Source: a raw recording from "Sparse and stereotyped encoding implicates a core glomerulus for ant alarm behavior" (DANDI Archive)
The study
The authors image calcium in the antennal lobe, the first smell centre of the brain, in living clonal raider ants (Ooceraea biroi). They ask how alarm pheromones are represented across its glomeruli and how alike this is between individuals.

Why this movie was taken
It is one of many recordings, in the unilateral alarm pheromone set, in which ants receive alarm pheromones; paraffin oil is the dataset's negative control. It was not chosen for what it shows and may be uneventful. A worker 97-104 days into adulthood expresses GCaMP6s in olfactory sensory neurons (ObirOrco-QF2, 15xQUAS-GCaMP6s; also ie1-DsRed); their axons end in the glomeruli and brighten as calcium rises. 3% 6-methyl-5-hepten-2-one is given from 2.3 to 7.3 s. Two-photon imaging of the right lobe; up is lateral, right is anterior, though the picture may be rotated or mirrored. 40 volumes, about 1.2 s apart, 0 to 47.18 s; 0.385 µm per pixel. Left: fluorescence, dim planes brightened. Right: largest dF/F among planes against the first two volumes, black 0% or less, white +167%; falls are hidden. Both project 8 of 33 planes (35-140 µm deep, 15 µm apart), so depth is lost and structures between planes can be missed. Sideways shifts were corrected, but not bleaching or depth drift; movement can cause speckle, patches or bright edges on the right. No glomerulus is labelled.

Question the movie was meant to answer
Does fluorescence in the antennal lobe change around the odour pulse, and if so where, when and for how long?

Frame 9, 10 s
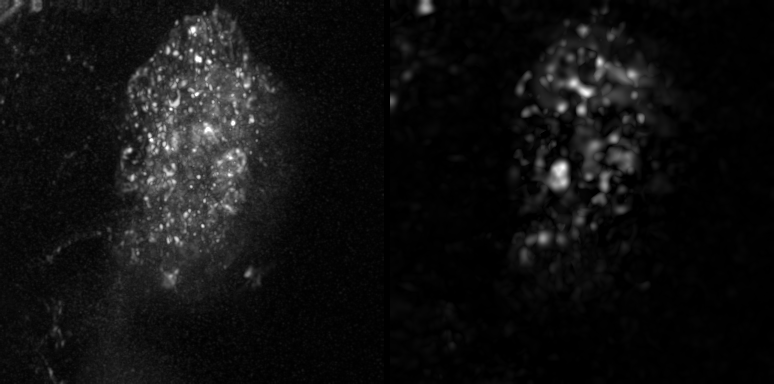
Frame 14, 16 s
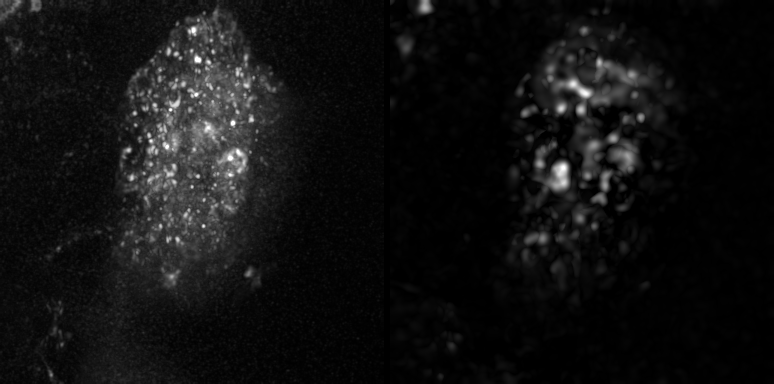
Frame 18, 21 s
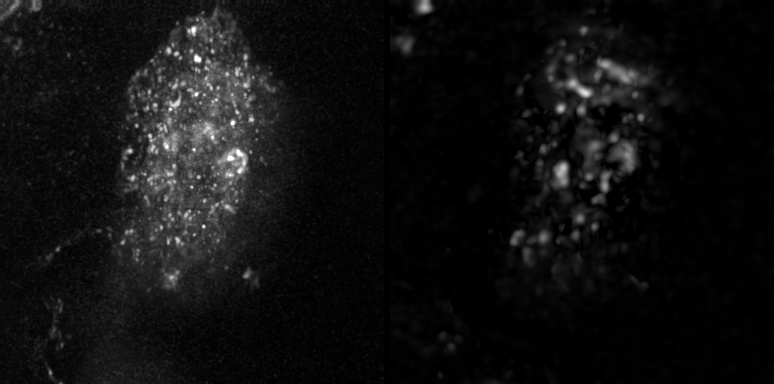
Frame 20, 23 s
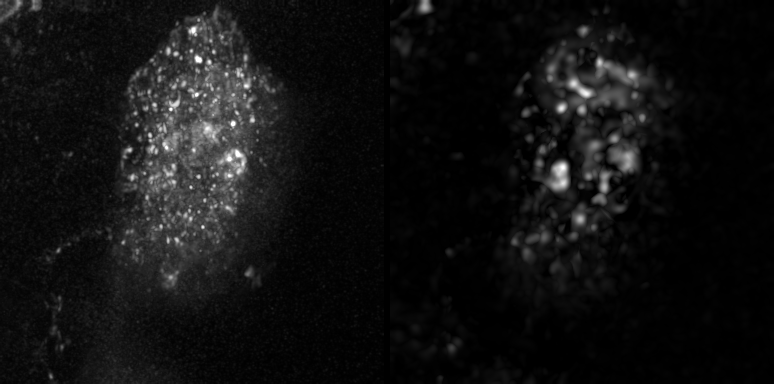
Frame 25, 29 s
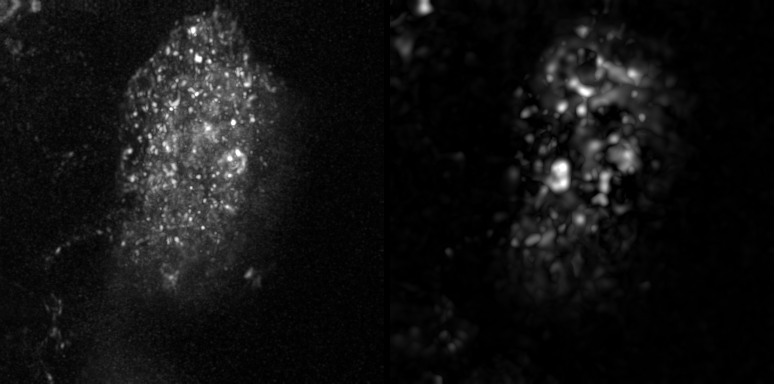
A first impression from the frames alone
One glomerulus appears to gain calcium late and keep it for tens of seconds. Seen: the ring of sensory-terminal fluorescence brightens from about 8.5-9.7 s, is clearest near 21 s, sags, and at 45-47 s is crisp and brighter than at 0 s, after most other raised sites have faded. It begins to rise once the large displacement has levelled off, and the notes report the same ring rising in another trial of this odour on this ant but not with 4-methyl-3-hexanol. Inference: a sparse, odour-specific and unusually slow input, from lingering odour or continued receptor neuron firing. Residual depth mismatch could still contribute.

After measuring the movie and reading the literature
One smell glomerulus brightens slowly after odour
After a five-second puff of one alarm scent, one glomerulus in an ant's smell centre brightens, peaks 13 to 18 seconds after the puff ends and is still partly raised at 44 to 47 seconds, in 2 of 2 trials of this ant; whether the scent itself lingers was not measured.

No blank (paraffin oil) trial, odour measurement or depth-resolved stack was available, so the cause is untested. What is seen is that one glomerulus brightens after 6-methyl-5-hepten-2-one in 2 of 2 trials of one ant.

In this movie the ring's brightness relative to the lobe leaves baseline at about frame 10, peaks at 1.20 at 20.6 s, sags to about 1.09 and is about 1.21 at 45-47 s. Among all glomerulus-sized windows it rises most in 4 of 4 comparisons. It rises while the lobe holds a new, stable pose and its surround stays flat. Several measurements go the other way. The unnormalised mean gains only 11%, the strict onset is frame 15, the never-saturated ring pixels are flat, and the final jump coincides with a movement. The maximum projection of planes 15 µm apart could produce part of this.

The second trial is stronger evidence. With a steadier pose, ring/lobe starts at frame 8, peaks at 1.42 at 25 s and is 1.20 at the end; unsaturated pixels rise too. The same test in the 4-methyl-3-hexanol trial finds a different glomerulus (1.60-fold), showing that it detects a visible response, while the ring falls there. Of two movies of this odour from other subject ids, one shows a sustained rise at a similarly placed glomerulus and one does not; their lobes look alike enough to be one animal, and homology with this ring is inferred. So beyond this ant the count is 1 of 2.

The first reader called the onset late. It is not: the control glomerulus also begins at frame 8, and the lab's later paper takes frames 1-5 as baseline. The later peak (frames 18 and 22 against 9) is the difference best supported. Long duration is less secure: relative to the lobe, the control has a small tail and half-falls at 21.8 s, and in the main movie the ring half-falls at 25.4 s, a similar half-width. Selectivity rests on one trial of one other odour, in which the ring's baseline was drifting.

Lingering odour and prolonged axonal calcium remain equally likely for the persistence. Prolonged calcium in sensory axons is known in flies, and the nearest opened ant paper, PMC11265976, reports one slower decline for a different odour. What would be left as new is this odour's slow response in one glomerulus, but the source paper could not be read and may plot it. I judge it a real, probably odour-evoked response and a new case of a known kind.

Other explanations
Cause of the rise:
1. Depth drift or projection (about 12% for the whole effect; likely part of the jump at frames 37-38). Eight planes 15 µm apart, maximum-projected, cannot hold a 12 µm glomerulus at constant sampling, so a small depth shift can brighten it. For: pose shift at 2-6 s, unreturned blob, few bright pixels carry the rise in main. Against: plateau pose with flat annulus, steadier repeat with unsaturated pixels also rising.
2. Spontaneous or carried-over fluctuation (about 8%). For: in rec_16000713 ring/lobe falls from 1.05 to 0.82 without this odour, and the neighbour below it also falls, 1.14 to 0.75; shared fall favours drift, but earlier odour is possible and trial order is unknown. Against: rise follows the pulse in 2 of 2 trials.

Cause of the persistence, untested:
3. Lingering odour at antenna or tubing (about 45%). For: never measured. Against, weakly: a different odour's response half-falls by 21.8 s.
4. Prolonged receptor firing or axonal calcium (about 45%). For: known in fly sensory axons. Against: inseparable from 3 here.

Rejected: bleaching (wrong direction), duplicated frames, display contrast (fixed within a movie).

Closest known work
Nearest opened: PMC11265976 (same lab, strain, method). Same: sparse alarm pheromone responses, plus one slower-declining case (3-hexanone in PGb of old ants). Differs: no 6-methyl-5-hepten-2-one in its panel. Left as new against it: a slow rise and fall for this odour in one glomerulus - unless the unread source paper already plots it.
PMC10334690 (source; could not be opened).
PMC5960692 (opened): fly sensory axons show on, off and prolonged calcium responses, most positive ones ending within the 20 s recording; differs in species, odours, duration.
PMC6581506 (opened): fly axon-terminal calcium is sustained during stimulation, and slow decay outlasting the stimulus is noted in some glomeruli; mostly ongoing stimulation.
PMC3499765 (passages opened): fly sensory neuron dynamics depend on receptor type.
PMC13733831 (abstract only): spontaneous calcium events in pupal clonal raider ants.
PMC9941220 (opened, odour name not found).

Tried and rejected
- Bleaching, duplicate frames, display scaling as causes: rejected.
- Pure movement: tested by pose plateau, annulus, matched frame, and a rank of all glomerulus-sized windows after in-plane registration; does not explain the plateau rise, may inflate frames 38-40.
- 'Late onset' as a special property: rejected.
- My earlier reading that the control is back to baseline by 24 s: weakened. That used raw values in a dimming lobe; relative to the lobe it keeps a 2-9% tail at frames 23-35.
- Never-saturated pixels as confirmation in main: came out flat; in rec_16000812 positive, in rec_16002660 up to 1.23, in rec_16002627 none.
- The control glomerulus does not rise with this odour in either trial (0.83-0.96 after frame 7 in main, 0.96-1.07 in rec_16000812).
- Right-panel dF/F as the measure: rejected, motion-dominated.

